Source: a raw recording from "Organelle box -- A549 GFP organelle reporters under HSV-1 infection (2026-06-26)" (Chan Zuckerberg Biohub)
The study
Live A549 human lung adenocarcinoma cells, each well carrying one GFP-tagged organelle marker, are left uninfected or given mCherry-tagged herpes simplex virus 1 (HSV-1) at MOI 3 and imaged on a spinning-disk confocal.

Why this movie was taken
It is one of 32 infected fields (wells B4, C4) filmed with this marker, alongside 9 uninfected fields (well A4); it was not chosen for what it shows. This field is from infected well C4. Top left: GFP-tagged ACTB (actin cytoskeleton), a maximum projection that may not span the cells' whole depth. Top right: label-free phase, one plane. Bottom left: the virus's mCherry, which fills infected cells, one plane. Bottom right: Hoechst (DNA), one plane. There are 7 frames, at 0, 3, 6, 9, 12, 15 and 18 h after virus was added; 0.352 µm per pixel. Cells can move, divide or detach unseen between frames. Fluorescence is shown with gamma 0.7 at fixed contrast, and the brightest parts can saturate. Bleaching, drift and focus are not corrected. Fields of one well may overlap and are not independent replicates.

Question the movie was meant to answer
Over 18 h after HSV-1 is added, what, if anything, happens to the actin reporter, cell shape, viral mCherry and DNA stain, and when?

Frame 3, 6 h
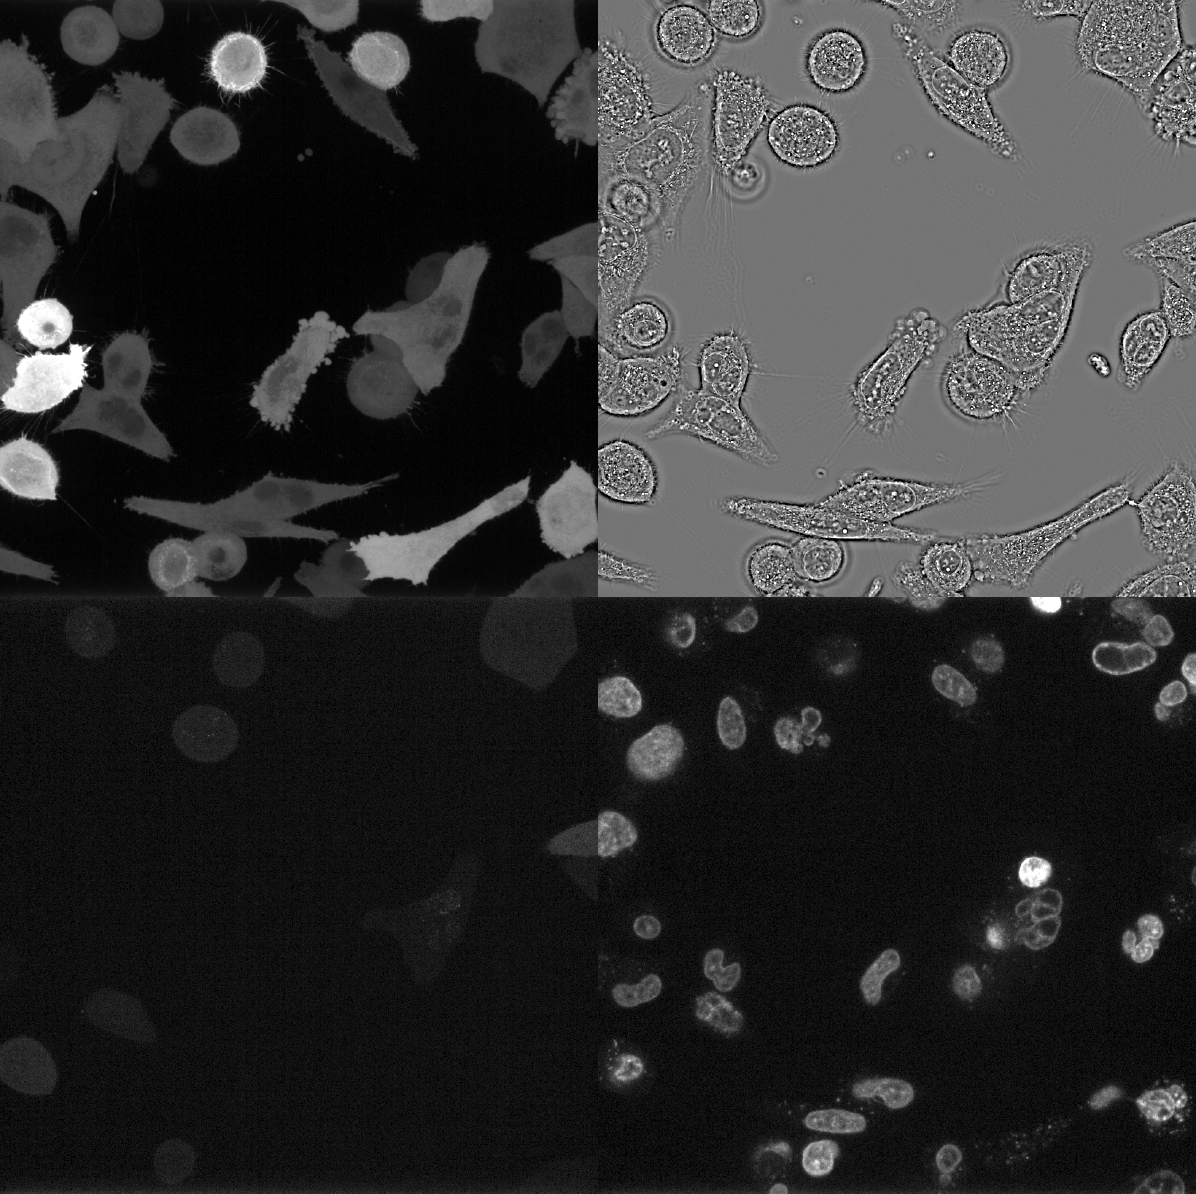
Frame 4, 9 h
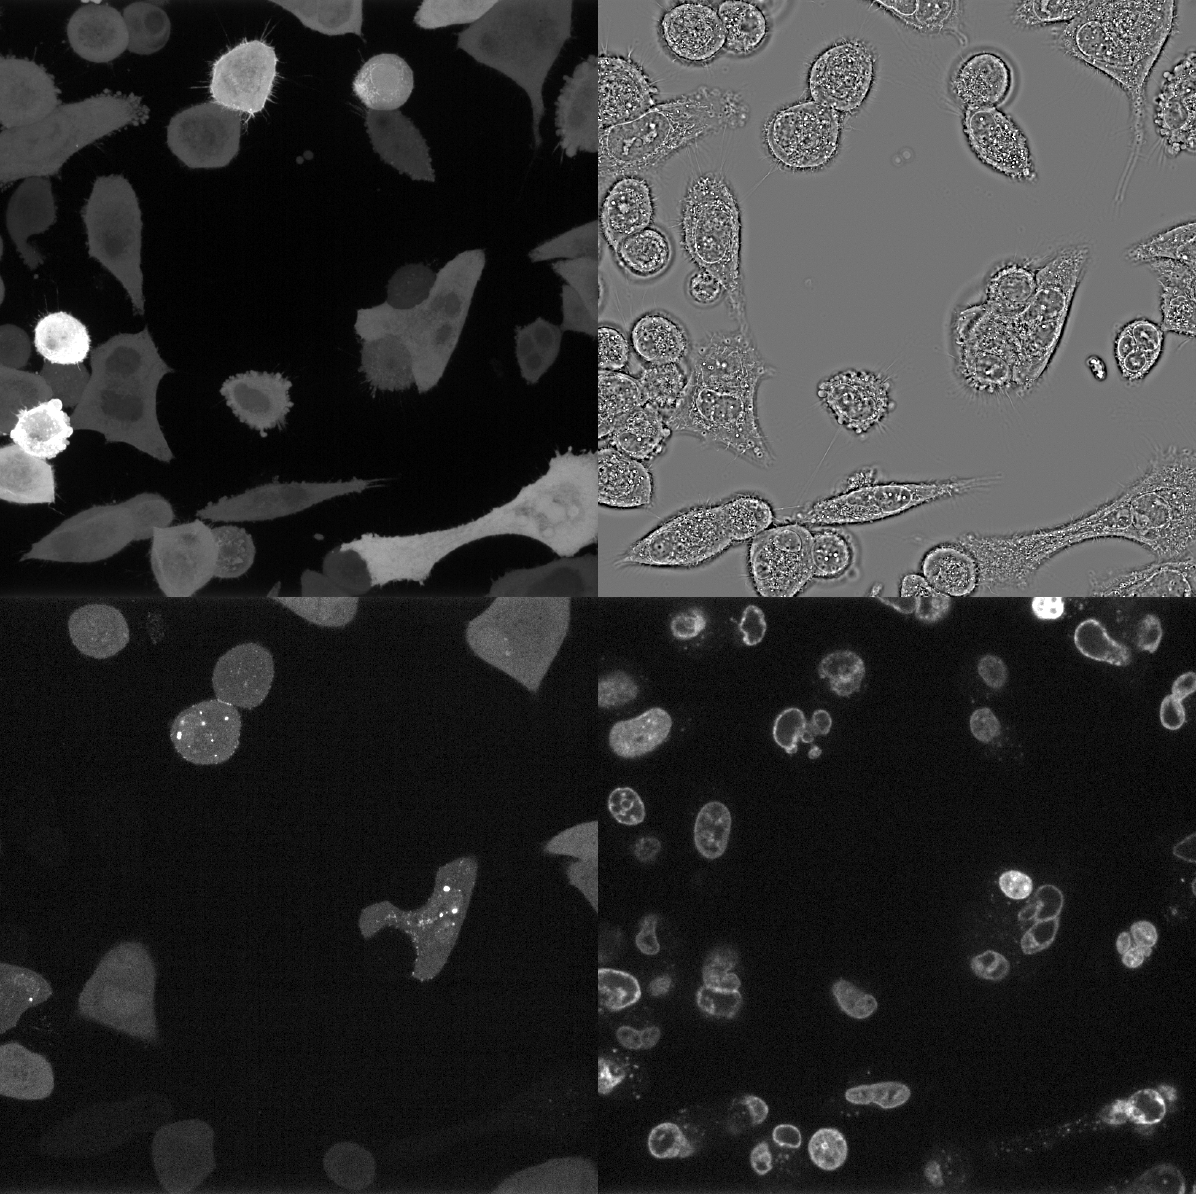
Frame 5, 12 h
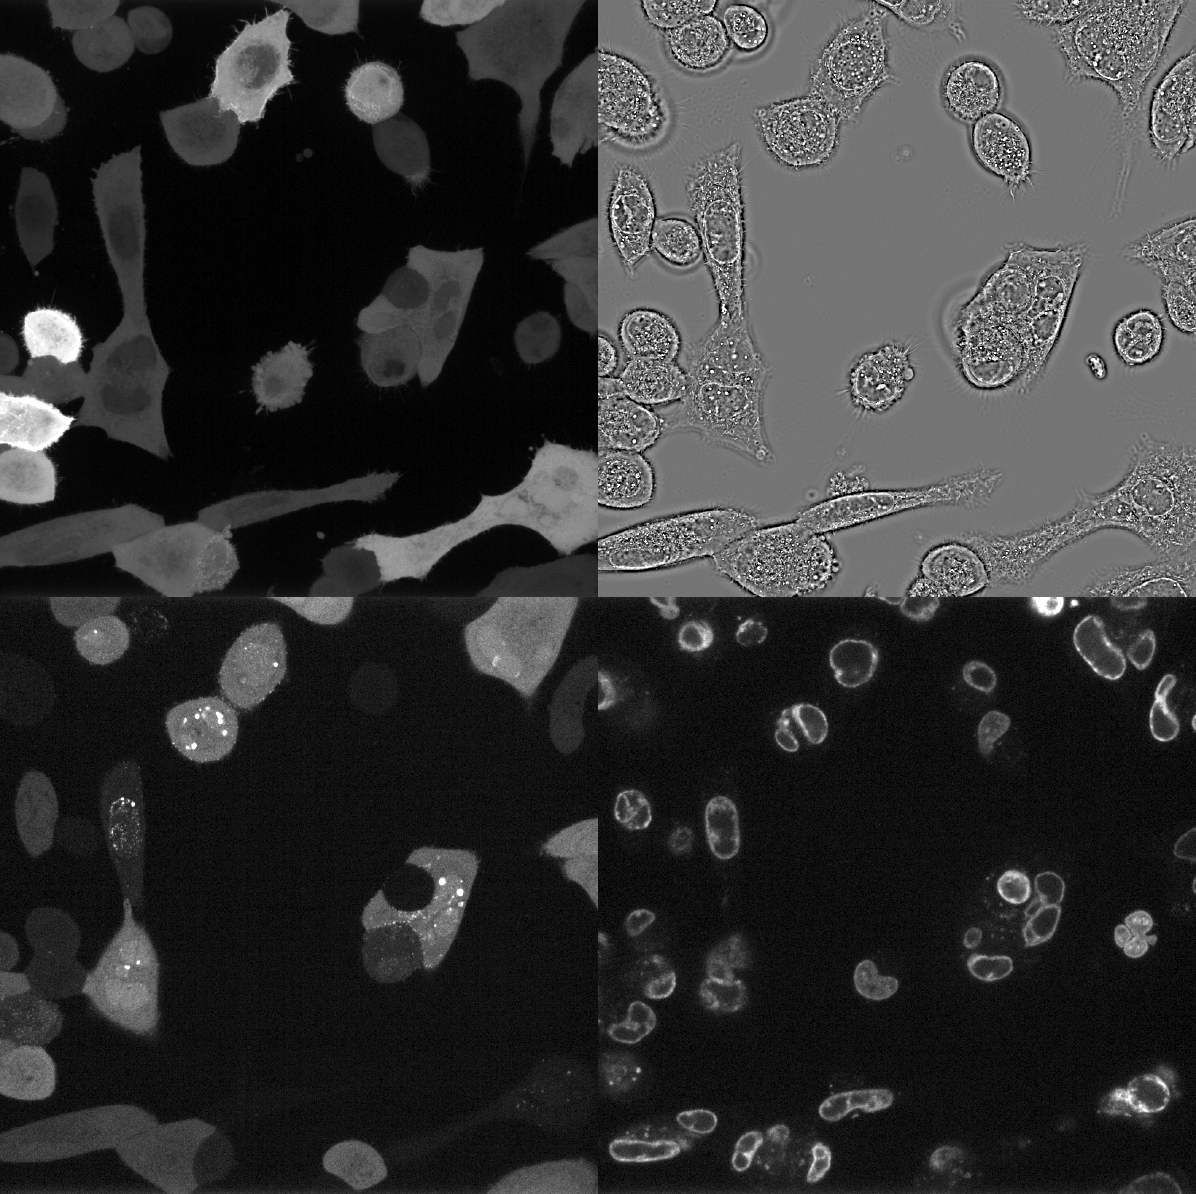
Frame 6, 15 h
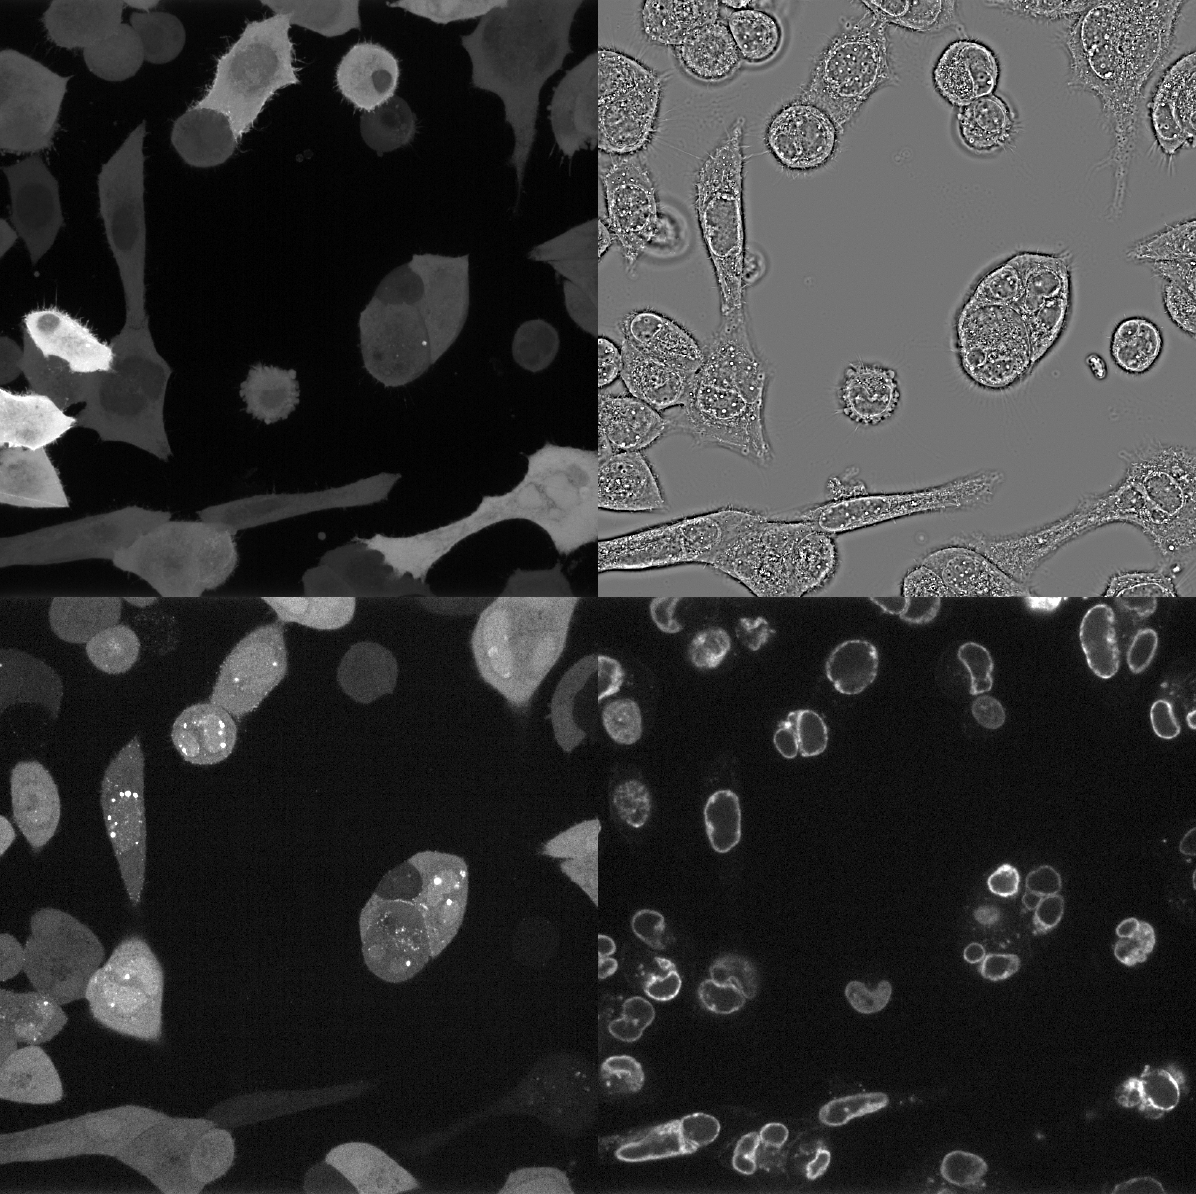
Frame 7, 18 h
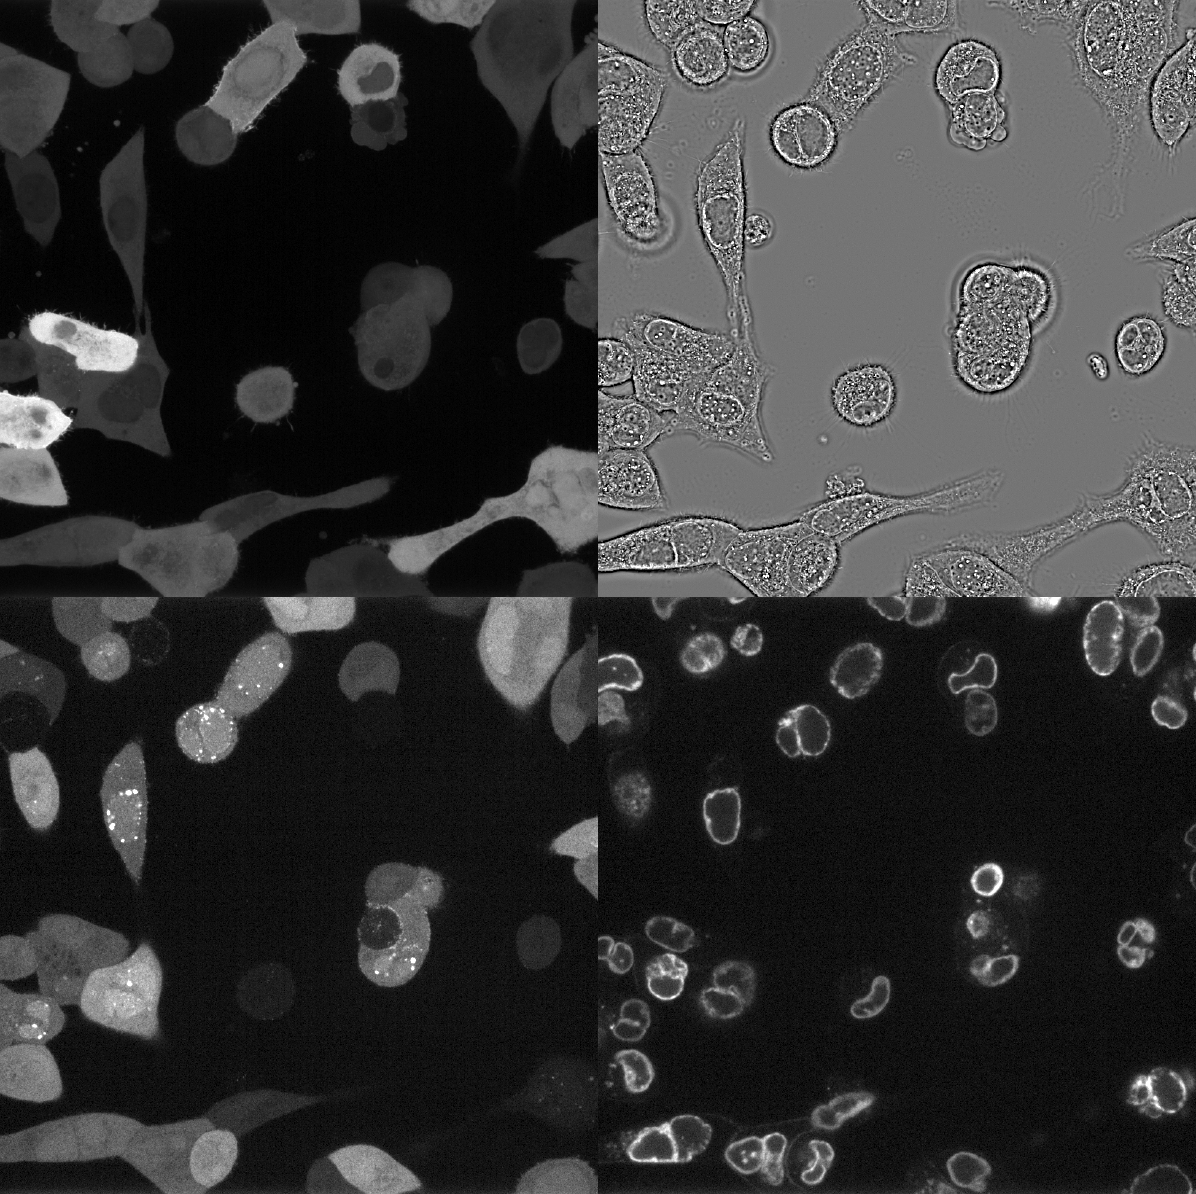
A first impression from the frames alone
Blebs and spikes are lost as viral expression starts, while low-mCherry cells bleb. Seen: the central cell blebs from 6 to 15 h while mCherry-dark with a filled nucleus, then is a smooth sphere at 18 h, the same frame in which faint mCherry and a Hoechst rim appear. The spiky left cell gains mCherry at 15 h and elongates and smooths by 18 h. The dark cell of the upper pair begins blebbing while it has little mCherry. Inference: blebbing may belong to a pre-expression state and be switched off by viral products that lower cortical contractility, or by restored membrane-cortex attachment. Known: HSV-1 US3 kinase alters host actin and cell shape, so a viral cause is plausible. The sample is only a few cells.

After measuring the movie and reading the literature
Infected cells bleb mostly before viral reporter appears
In four fields of herpes-infected lung cells, surface blebbing was seen mostly in cells whose viral red reporter was still absent or faint (31 of 32 blebbing cell-frames), but whether the virus switches the blebbing off was not tested.

The causal tests could not be run: no ROCK inhibition, myosin reporter, US3-null virus, minute-scale imaging or fully blind rescoring. What follows is timing and association in four fields from two wells.

The central cell behaves as described. It blebs for four frames (6-15 h) with mCherry at background; at 18 h it is smooth, faintly red and has a rimmed nucleus. The other named cells fit less well. The upper-left-edge cell has spikes, not blebs. The bright cell below it blebs at 9 h, already faintly red, and is spread at 12 h. The dark cell of the upper pair has its largest blebs at 18 h, when just detectably red. Spikes persist in strongly red cells, so that half of the title fails.

The bleb half repeats. I listed blebbing cells from GFP and phase, then read their mCherry. Of 32 blebbing cell-frames, 23 were dark, 8 intermediate and 1 strong; matching field and time predicts 8.7 dark and 15.4 strong. Counting one frame per cell from 9 h, 11 of 15 were dark and none strong. All 13 cells that lost their blebs had detectable mCherry in the first smooth frame, though 4 were already red while blebbing.

Whether loss follows mCherry is weaker. From dark blebbing frames, blebs were gone next frame in 9 of 11 cases where mCherry came on and 2 of 12 where it did not (p=0.003). Rescoring two ambiguous cells gives 8 of 11 against 3 of 11 (p=0.09), and transitions from one cell are not independent. One cell stopped blebbing while dark; an edge cell blebs while clearly red; a few uninfected cells look blebby.

The interpretation is therefore only partly supported. Dark does not mean pre-expression: the right-edge cell blebs with a rimmed nucleus and no visible mCherry. Most dark cells turn red within one or two frames anyway, so a passing contractile phase and reporter onset may follow one clock. An aborted apoptotic response is also possible.

Projection or gamma is an unlikely source: blebs are at the cell edge and mostly visible in phase too, and gamma was undone. Missing mCherry is unlikely to be focus, since nuclei are sharp in the Hoechst plane.

The record has no paper. The nearest work opened, PMC7948757, places HSV-1 blebbing late in fibroblasts, with strong late reporter; HSV-1 roughening in HeLa is also late, and vaccinia gives an analogue of early contraction then flattening. What remains new is the order in A549, not its cause; I found no report of it in the searches made.

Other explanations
1. Shared infection clock, no off-switch (about 45%). For: dark nuclei fall from 102 to 43 to 13 between 6 and 12 h, so most cells turn red within one or two frames anyway; the coupling test is fragile. Against: the central cell blebs for four dark frames and is smooth only when red; one cell.
2. Ordinary retraction or division blebbing (about 15%). For: a few blebby uninfected cells; cell E stopped at 6 h while dark. Against: sustained round blebbing looks much rarer in controls.
3. Early apoptotic response later blocked by the virus (about 15%, overlaps the off-switch). For: order fits the known HSV balance (PMC3185536). Against: nuclei of the tracked cells are not fragmented and several respread; no caspase readout.
4. Single-plane mCherry missing round cells (under 5%). Against: Hoechst, also one plane, cuts nuclei sharply in blebbing frames, and other round cells are red.
5. Observer bias and nucleus denominators: make p-values indicative; a fully blind rescoring was not done.

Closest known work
Nearest: PMC7948757 (opened, passages read). Dual-reporter HSV-1 (ICP0/gC-mCherry) in HFF, MOI 3. Same: cell shape staged against viral reporters. Different: rounding at stage 3 and blebbing plus thin protrusions at stage 4, with late reporter strong, attributed to cytotoxicity. Left as new: the opposite order in A549, bleb-bearing cells mostly before detectable reporter.
PMC6249643 (opened, passages read). Vaccinia: more blebbing cells with AraC over 2-8 h; discussion cites rounding early and flattening late. HSV-1 in HeLa: CPE from 8-10 h, roughening at 16 h; no loss of blebs with reporter onset in the passages read.
PMC3185536 (opened, passages read): HSV apoptosis balance, blebbing with pro-apoptotic mutants; a lead on mechanism.
PMC13431605 (opened, passages read): US3 early F-actin gain, late disassembly; no bleb timing.
PMC5425256 (not opened, abstract): vaccinia F11 drives ROCK contraction from 2 h.

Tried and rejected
Automated edge roughness: negative edges exceed strong ones in all 16 field-times from 6 h where both were reported, but faint edges exceed negative ones in several (C4_9 12 and 18 h, B4_3 9 and 12 h, B4_8 18 h), and uninfected edges score as high (0.07-0.16); it also marks ruffles and corners, so it is not evidence for blebs.
'Spikes lost with mCherry' rejected: filopodia persist in red cells.
Left out of counts: a flat, ragged-edged dark cell in B4_8 (mCherry about 0 to 15 h). Top-edge cell R of B4_8 reads 9-25 from frame-edge glow but looks dark; it is in the counts of checks as intermediate at 12 h, and left out of a check.
A third control could not be opened. Not runnable here: fully blind rescoring, minute-scale imaging, myosin II reporter, ROCK inhibition, US3-null virus, all 32 fields.
Raw-data artefacts: no averaging over time. The GFP maximum projection could hide blebs on top of a cell, so only edge blebs count; most were also seen in phase. Gamma was undone before measuring. Three-hour excerpts cannot give order within an interval.

